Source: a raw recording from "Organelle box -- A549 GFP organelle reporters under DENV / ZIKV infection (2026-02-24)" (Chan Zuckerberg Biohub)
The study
Live A549 human lung adenocarcinoma cells, each well carrying one GFP-tagged organelle marker, were imaged in 3D every 6 h on a spinning-disk confocal under four conditions: two uninfected replicate wells, Dengue virus and Zika virus. The collection allows organelles to be compared across conditions; nobody chose this field for what it shows, and it may be uneventful.

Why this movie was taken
It is one uninfected control field (well A2) for the TOMM70 marker. Two grey panels show the same field. Left: GFP-TOMM70, marking the mitochondrial outer membrane, as a maximum projection that may not span the cells' whole depth; it is reduced in size, shown with gamma 0.7 and fixed contrast, and the brightest parts can saturate. Right: label-free phase, one plane, reconstructed from brightfield. Scale 0.352 µm per pixel. Only 4 frames, at 0, 6, 12 and 18 h after the first; filming began a few hours after virus was added to the infected wells. Cells can move, divide or detach unseen between frames. Bleaching, drift and focus are uncorrected. The machine-predicted nucleus and membrane channels are not shown.

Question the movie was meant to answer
Without virus, what do the mitochondrial marker and the cells look like over 18 h, and does anything change, as a baseline for infected wells?

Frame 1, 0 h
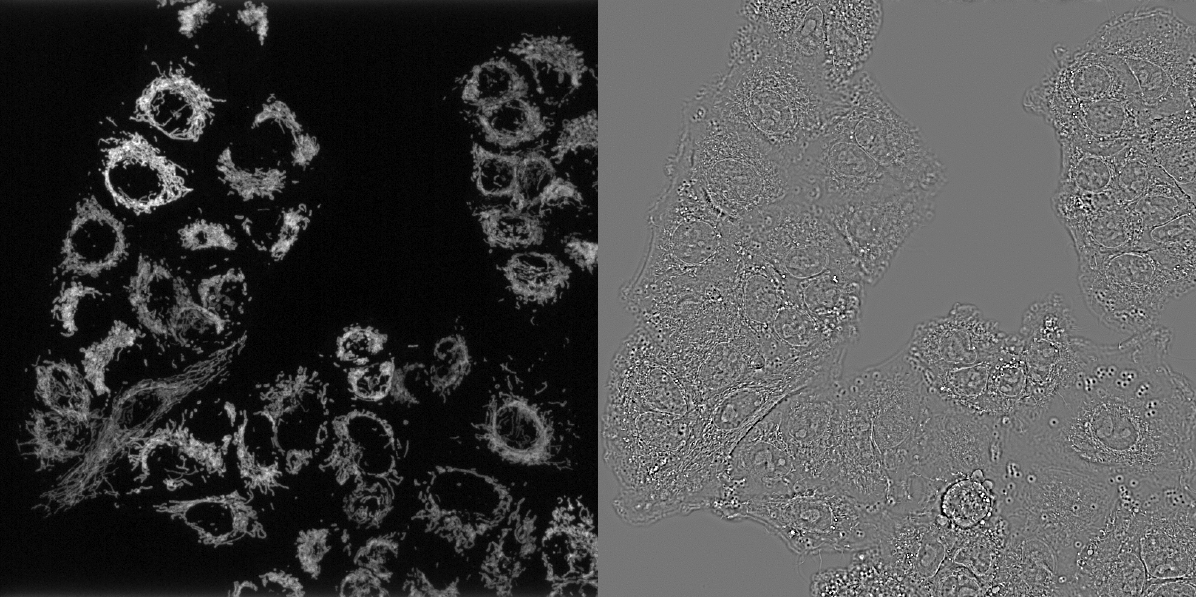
These A549 cells are lung epithelial tumour cells growing as adherent islands, and GFP-TOMM70 outlines their mitochondria. TOMM70 is an outer-membrane receptor that, in other work, takes precursor proteins from cytosolic chaperones for import and also supports MAVS antiviral signalling. Mitochondria are carried along microtubules and remodelled by fusion and fission, so their shape and placement report cell state. Without virus, this field tests how much they change through growth, migration and division alone.

The cells look healthy and interphase for the most part. Most gather their mitochondria around the nucleus, as a ring or a one-sided crescent, and send short tubules outward, while the thin spread margins facing open substrate hold few. Distinct threads, rather than uniform fragments, suggest that fusion and fission are roughly balanced. One elongated cell lays long mitochondria parallel to its axis, probably following aligned microtubules. Two neighbours carry much stronger TOMM70 signal than the rest, which could mean more tagged protein or denser, thicker mitochondrial packing.

The islands are part confluent, with room to spread. Near the lower island's middle, one cell has rounded up with small surface protrusions; it may be entering division or dying, and this single time point cannot decide.

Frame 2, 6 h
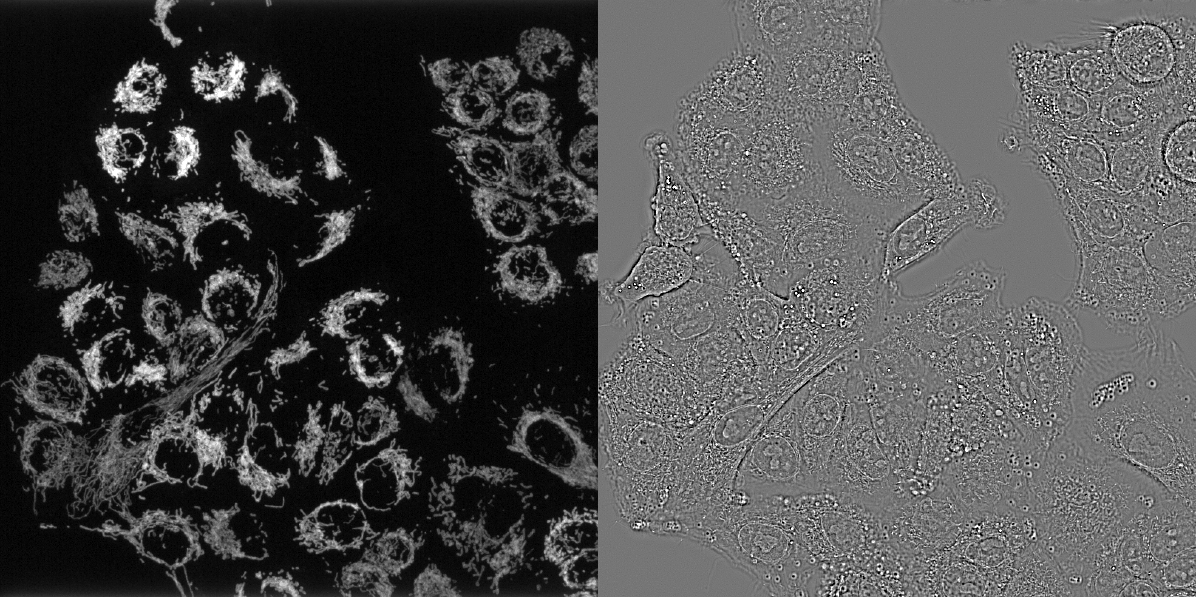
The culture is proliferating, and mitochondria are being shared out between daughter cells. Where two strongly labelled neighbours sat, four smaller cells with similarly strong TOMM70 signal now lie, so both probably divided unseen: each covers about half the mitochondrial area of a former cell (roughly 180-230 µm² against 410-480 µm²). That all four stay brighter than their neighbours favours a heritable difference in tagged-protein level, although tighter packing may add to it. Lower on the same margin, one ring-shaped cell is apparently replaced by two dim, compact, refractile cells, each with about half its signal, probably daughters still respreading.

In the right-hand island, two cells are now large, smooth and round. The upper one has fine retraction fibres at its edge and short mitochondria packed through its body, except for an off-centre zone open at one side. It looks mitotic: in other cells mitochondria fragment as mitosis begins (PMC8595210), and the empty zone is probably where chromosomes and spindle lie.

The rounded cell seen at 0 h is gone; it may have divided and flattened or detached. The elongated cell keeps its long, parallel mitochondria, now spanning about 115 µm rather than 93 µm and fanning out at one end. The islands have spread toward each other and now touch at their lower end, and a narrowed cell on the facing flank pushes a ruffled tip into the gap still open above. Interphase cells retain threadlike, perinuclear networks, with no general fragmentation.

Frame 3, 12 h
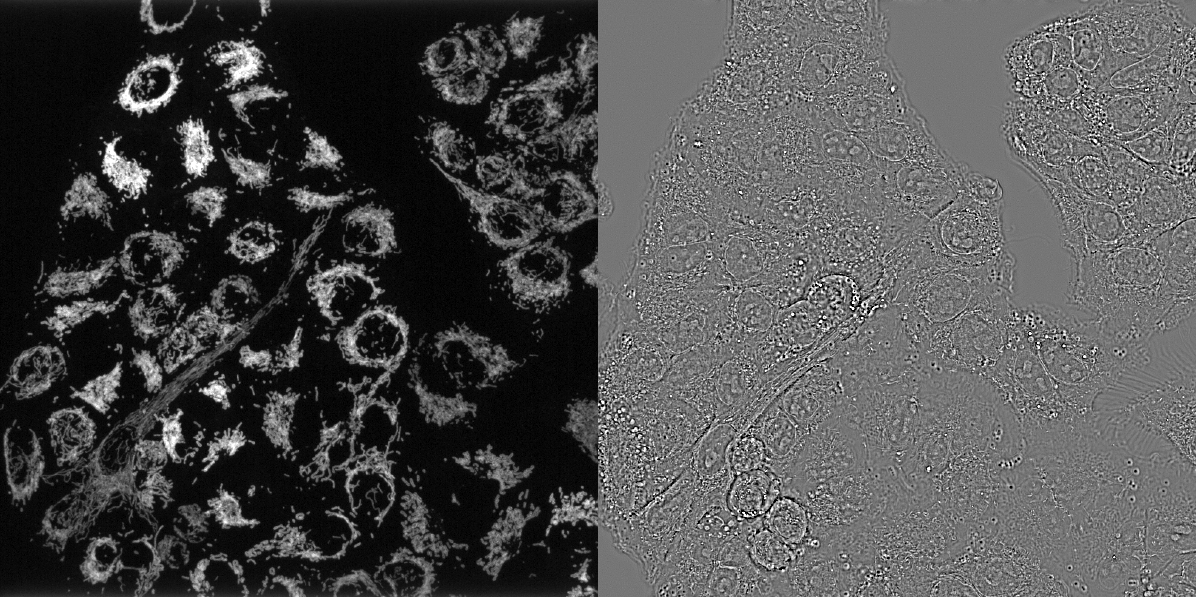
The cells are finishing divisions and closing gaps, while mitochondrial organisation stays tied to cell shape. Cell-free area has fallen to about 12% of the field, from 26% at 0 h. The two large round cells in the right-hand island are gone; smaller, flat cells fill that area, consistent with completed mitosis. The two refractile cells on the left margin have also flattened into a smooth sheet, which favours respreading over death.

The elongated cell has stretched much further between its neighbours. Its mitochondria remain long and parallel and now span about 150 µm, reaching well into the new extension, so transport has probably kept pace along aligned microtubules.

About four rounded, granular cells have appeared near its wide end, with another further up its shaft. Two of the four carry weak TOMM70 signal, about 60% of the field average, while the other two sites are near average; the weak pair may be low expressors or partly above the projected depth. At least one shows a nuclear outline, so it does not look mitotic; they could be recent daughters or stressed cells.

Strongly labelled cells persist in the same region, further supporting inherited expression. Tubules remain distinct, though many cells hold them in tighter clumps, probably reflecting crowding. In the very broad, thin cells on the lower right, threads seen at 0 h have given way to mostly short pieces gathered in separate patches.

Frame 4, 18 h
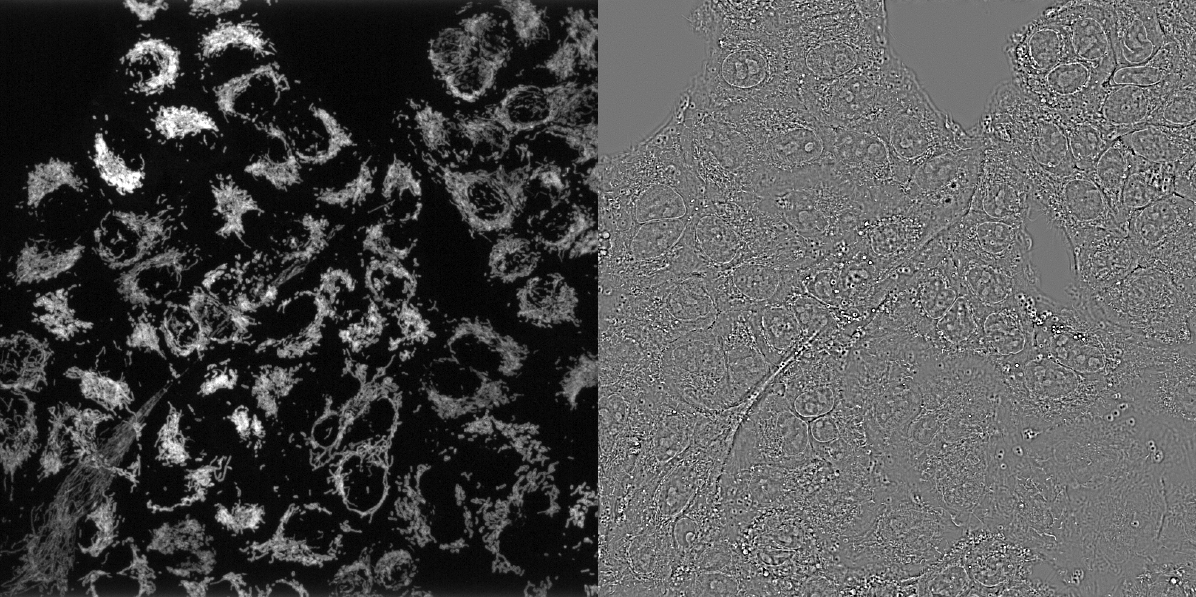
The culture is closing into a more continuous sheet, and its longest cell now holds most of its visible mitochondria in its wide end. The two islands, already joined lower down, now also touch along their upper flank, leaving a small cell-free pocket between the two contacts; only about 7% of the field remains bare.

The elongated cell's mitochondria, a continuous bundle along its shaft at 12 h, now taper to a few short dim pieces where the shaft narrows. They fan out in the wide end, whose nucleus appears to lie some 15 µm further from the extension, although a similarly dim neighbour may contribute to the fan. Aligned, dim threads reappear further up the same line, and a narrow refractile shaft still links the two regions, but brighter cells cover part of the stretch between. The cell is probably migrating toward its wide end and thinning a stretched tail that has room for few mitochondria; alternatively, the shaft may have risen out of the projected depth.

The four rounded cells are gone. Flat cells occupy their area, including granular ones with similarly low TOMM70 signal where the dim pair sat, which favours respreading for those, though unseen detachment of others remains possible. Beside the upper shaft, where another granular cell had rounded, a cell now holds scattered short mitochondria, a local change that may reflect stress or recent division.

Elsewhere, threadlike perinuclear crescents and unequal TOMM70 levels persist. There is no culture-wide fragmentation: without virus, division, crowding and migration alone probably rearrange mitochondria substantially.

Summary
A549 cells position their mitochondria according to shape, neighbours and the cell cycle. GFP-TOMM70 marks the outer membrane, so it reports where the organelles lie and what form they take, not import or respiration.

At 0 h most cells held threadlike mitochondria in perinuclear rings or crescents, and one elongated cell carried long parallel ones. By 6 h two strongly labelled cells had apparently become four, each with about half the mitochondrial area, while two large round cells in the right-hand island looked mitotic, one with short mitochondria packed around an empty zone. By 12 h flat cells filled their place, consistent with completed division, and the elongated cell's mitochondria spanned about 150 µm, up from 93 µm. Several rounded, granular cells appeared beside it and were gone at 18 h; low-TOMM70 flat cells where the dimmest pair sat favour respreading for those.

The islands first touched at their lower end by 6 h and along their upper flank by 18 h. By then the elongated cell's visible mitochondria lay mainly in its wide end, thinning to a few pieces along the narrowed shaft. Fusion, fission and transport probably drive these rearrangements, but 6 h intervals hide them.

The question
The movie answers partly. Without virus, all four frames show mainly perinuclear, threadlike mitochondria and large, persistent differences in TOMM70 level between cells. The culture does change: cells apparently divide (6 and 12 h), islands join (from 6 h), bare area falls from about 26% to 7%, many networks look more clumped as the sheet fills (12 and 18 h), and single cells round up (0, 6 and 12 h). Labelled area rises from 23% to 33% of the field, while average brightness within it rises only about 15%, mostly by 6 h. No culture-wide fragmentation, collapse or loss of signal is evident: pieces under 3 µm make up about 6% of traced mitochondrial length throughout, much as in two other uninfected fields, one from the second well. Rounding, clumping or a few short mitochondria in infected wells would therefore not by themselves indicate infection. Few fields, four time points, possible saturation and incomplete depth prevent firm rates or intensity baselines.

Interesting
1. The elongated cell's mitochondria went from a continuous bundle along the shaft (12 h) to a taper with sparse pieces (18 h). Its narrowing tail may exclude or lose mitochondria as the cell moves. I am fairly sure of the thinning in projection, but brighter neighbours hide part of the shaft and the cause is unknown. Minute-scale, full-depth imaging with a microtubule label, with and without mild nocodazole, would test it.

2. Strong TOMM70 signal stayed clustered from two cells at 0 h to several later, suggesting inherited expression, perhaps from differing tag copy number or locus activity. Confidence is moderate, because lineages were not tracked and compact daughters look brighter through packing. Frequent imaging, sorting and regrowing bright and dim cells, and comparison with total TOMM70 and another mitochondrial marker would separate expression from mitochondrial mass.

3. Very broad, thin cells at the lower right held threads at 0 h but sparse, mostly short mitochondria by 12 h. Spreading, polyploidy or senescence could explain this; confidence in the cause is low. DNA content, a senescence assay, and mitochondrial length measured against cell area would distinguish these.

